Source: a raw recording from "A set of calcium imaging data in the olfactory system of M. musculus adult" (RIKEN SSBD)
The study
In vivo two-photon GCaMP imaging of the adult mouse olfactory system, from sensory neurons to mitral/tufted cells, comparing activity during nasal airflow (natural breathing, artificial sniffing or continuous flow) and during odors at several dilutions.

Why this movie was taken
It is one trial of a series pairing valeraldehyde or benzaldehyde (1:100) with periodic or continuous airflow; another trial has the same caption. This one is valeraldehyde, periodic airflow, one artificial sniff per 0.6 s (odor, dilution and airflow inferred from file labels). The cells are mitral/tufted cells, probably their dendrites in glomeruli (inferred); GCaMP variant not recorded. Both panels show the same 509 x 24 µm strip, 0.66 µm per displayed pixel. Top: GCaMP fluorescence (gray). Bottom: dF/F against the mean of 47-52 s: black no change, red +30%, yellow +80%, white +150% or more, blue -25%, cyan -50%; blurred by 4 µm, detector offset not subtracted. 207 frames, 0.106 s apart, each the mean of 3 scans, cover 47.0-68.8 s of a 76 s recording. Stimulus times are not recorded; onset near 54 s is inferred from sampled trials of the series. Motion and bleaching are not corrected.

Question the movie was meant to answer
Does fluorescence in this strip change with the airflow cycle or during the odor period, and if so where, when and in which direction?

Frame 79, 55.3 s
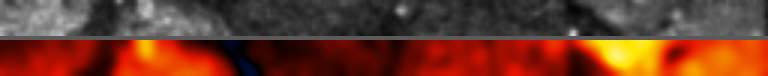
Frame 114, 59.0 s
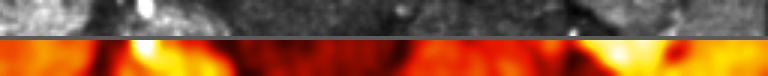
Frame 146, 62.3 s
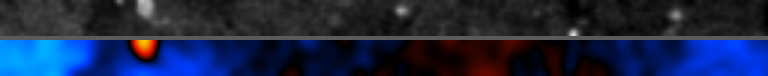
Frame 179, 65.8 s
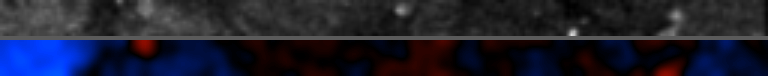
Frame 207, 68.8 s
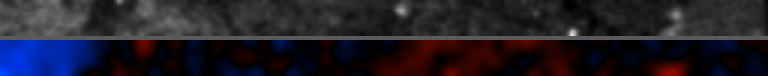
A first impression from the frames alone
Odor leaves one airflow-driven glomerulus with a weakened sniff pulse for seconds, and the loss does not scale with odor response size. Seen: after the last odor volley (~60.3 s) the brightest patch sinks to about 40% below its pre-odor mean. Its sniff swing is about half the clean-air size at 62.3 s, ~70% at 65.8 s and 80-85% at 68.8 s, with most of the loss in the peak. The wedge had about twice the odor response (>120% against 60-70%) yet returns to its mean with no clear undershoot. The notes record the same loss in the matching trial. Inference: odor and airflow share a depressible stage in this glomerulus, in sensory neurons, at their terminals, or through feedback inhibition. Because the wedge has little airflow drive to lose, its lack of undershoot suggests that the drop is withdrawal of sniff-driven calcium rather than active suppression. Recovery within seconds argues against bleaching.

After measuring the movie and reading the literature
After-odor loss of airflow response differs between glomeruli
In two of two trials, after about six seconds of one odor, two of three airflow-driven spots in a strip of mouse olfactory bulb pulsed at less than half strength with each puff of clean air and stayed weak for several seconds, while the third, which also responded strongly to the odor, was normal again within about two seconds.

Two missing controls come first: there is no blank-odor trial and no airflow record, and the one benzaldehyde trial with periodic airflow gives a mixed answer. Cause is therefore inferred.

Three glomeruli in this strip pulse clearly with artificial sniffs of clean air. After about six seconds of valeraldehyde all three pulse at less than half strength. In two of the three (A, the brightest, and its neighbour B) the weakness lasts for seconds; in the third (F) it is gone by the fourth fitted sniff and followed by an overshoot. This holds in two of two trials. A's swing rises from 0.43 to about 0.85 by 69 s, with its timing in the cycle unchanged; most of the loss is in the peak. The recovery constant is 5-6 s if full recovery is assumed, 2-3 s with a free end level.

The first reader saw one affected glomerulus and compared it with the wedge. The wedge has almost no airflow pulse to lose. F is the better comparison: its odor gain matches B's, yet at 62.4-66 s every F block keeps at least 1.09 of its swing and no A or B block more than 0.76. Loss therefore does not simply follow odor response size, within these three glomeruli. F's recovery also rules out a lasting airflow drop, and drift, clipping and duplicated frames were checked.

Several measurements go against a simple reading. After benzaldehyde, which reduces A, A's pulse starts at 0.86 with a normal mean, but sags until at 62.4-66 s it is as low as after valeraldehyde; F sags too. Only the abrupt onset separates the odors. With continuous airflow the order reverses: A loses 12-14%, B almost nothing, F 24-47% and the wedge 18-31%. Odor peaks in A and B barely decline during the odor. A single scaling toward one floor, which would fit pure withdrawal of drive, works early but its best floor drifts later.

I favour an after-depression of excitatory drive shared by odor and airflow that differs between glomeruli, perhaps in sensory neurons or their terminals. Feedback inhibition and slow network drift remain open.

The nearest paper I opened, PMC4585128, shows habituation of glomerular odor responses over minutes after 30 s of odor. What is left as new is a clean-air probe, a scale of seconds, and unequal recovery among glomeruli. The likely source paper could not be viewed. One strip, probably one animal, three glomeruli, one odor: a real but modest finding.

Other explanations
Drop in airflow after valve closure. Against: F is above 1 while A is at 0.6-0.85. It may cause part of the first two low sniffs shared by A, B and F. ~0.05 for the slow part.
Bleaching, drift, focus. Against: recovers, baseline equal across trials, shift <=0.2 px in 126/127. ~0.02.
Feedback or lateral inhibition in the bulb. For: A is reduced during benzaldehyde; a bright cell-like spot in B stays active after valeraldehyde (3.15, 2.27, 1.47, 1.14 of pre). Against: that spot decays faster than A recovers, and after benzaldehyde region D stays ~5x elevated with A's mean near normal at first. But A then sags while D stays high, so slow inhibition from D is also possible. ~0.3.
Slow shift of network state. For: A and F both sag to ~0.6 late in 123; B's baseline ranges 0.22-0.39 between trials. Against: near-identical, abrupt, odor-locked time courses in 126 and 127. ~0.15.
Lingering odor acting as inhibitor or adapting agent. For: PMC6597857 infers incomplete odor clearance after stimulation. Against: valeraldehyde excites A, yet A is below baseline in the first fitted sniff. ~0.1, overlapping adaptation.

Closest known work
Nearest opened: PMC4585128 (passages): 30 s of odor reduces later mitral/tufted GCaMP glomerular odor responses to ~70% at 1 min, recovering by 6 min; attributed to peripheral adaptation. Same: after-effect of odor in glomeruli. Left as new: the probe is clean-air sniffing, the time scale is seconds, and glomeruli with similar odor gain recover differently.
PMC8474650 (passages): mitral/tufted adaptation arising in the bulb; cites substantial sensory-neuron recovery with a 6 s gap. Odor probe.
PMC8059884 (passages): suppressive mitral/tufted calcium nearly always accompanies reduced glutamate input. Favours a feed-forward origin; no post-odor sniff loss in passages read.
PMC3027679 (passages): deodorised airflow drives bulb rhythm and mitral/tufted locking in rat; no post-odor effect in passages read.
PMC6597857 (passages): clean-air inhalation responses in superficial tufted, not mitral, cells.
PMC3610170 (passages): awake offset responses depend on sniffing.
PMC7378796 (passages): respiration locking; cites mechanosensory work.
PMC4299258, PMC2094115 (shared odor/mechanical transduction, from memory): requested, not in the collection; leads only.

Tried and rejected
Wedge as key control: rejected; almost no airflow swing of its own in periodic airflow, and it does fall to 0.69-0.82 under continuous airflow.
Benzaldehyde as clean negative control: rejected on re-check. Only the early time course differs; at 62.4-66 s A is equally low.
Single-floor scaling as proof of pure withdrawal: rejected; best floor drifts with time.
A ~5 s recovery constant as a firm number: rejected; 1.9-4.1 s with a free end level across A and B.
First fit with a 0.618 s period: phase drifted; redone. F's exponential fits not used (overshoot).
Bright cell-like spot: 44-51% of samples clipped during odor, so its odor amplitude is not used; its columns were excluded from the block test. Registration failed on 123, so motion there is unchecked.
Could display or excerpting produce it? Averaging 3 scans leaves 5-6 samples per sniff and applies equally before and after; the strip projection gives the same result in separate blocks; gray is nearly linear with dF/F (r >0.997); gray does not clip in A (<1% of pixels); no duplicated frames. The excerpt end at 68.8 s does limit the recovery estimate.
Searches for post-odor loss of clean-air sniff responses found none.

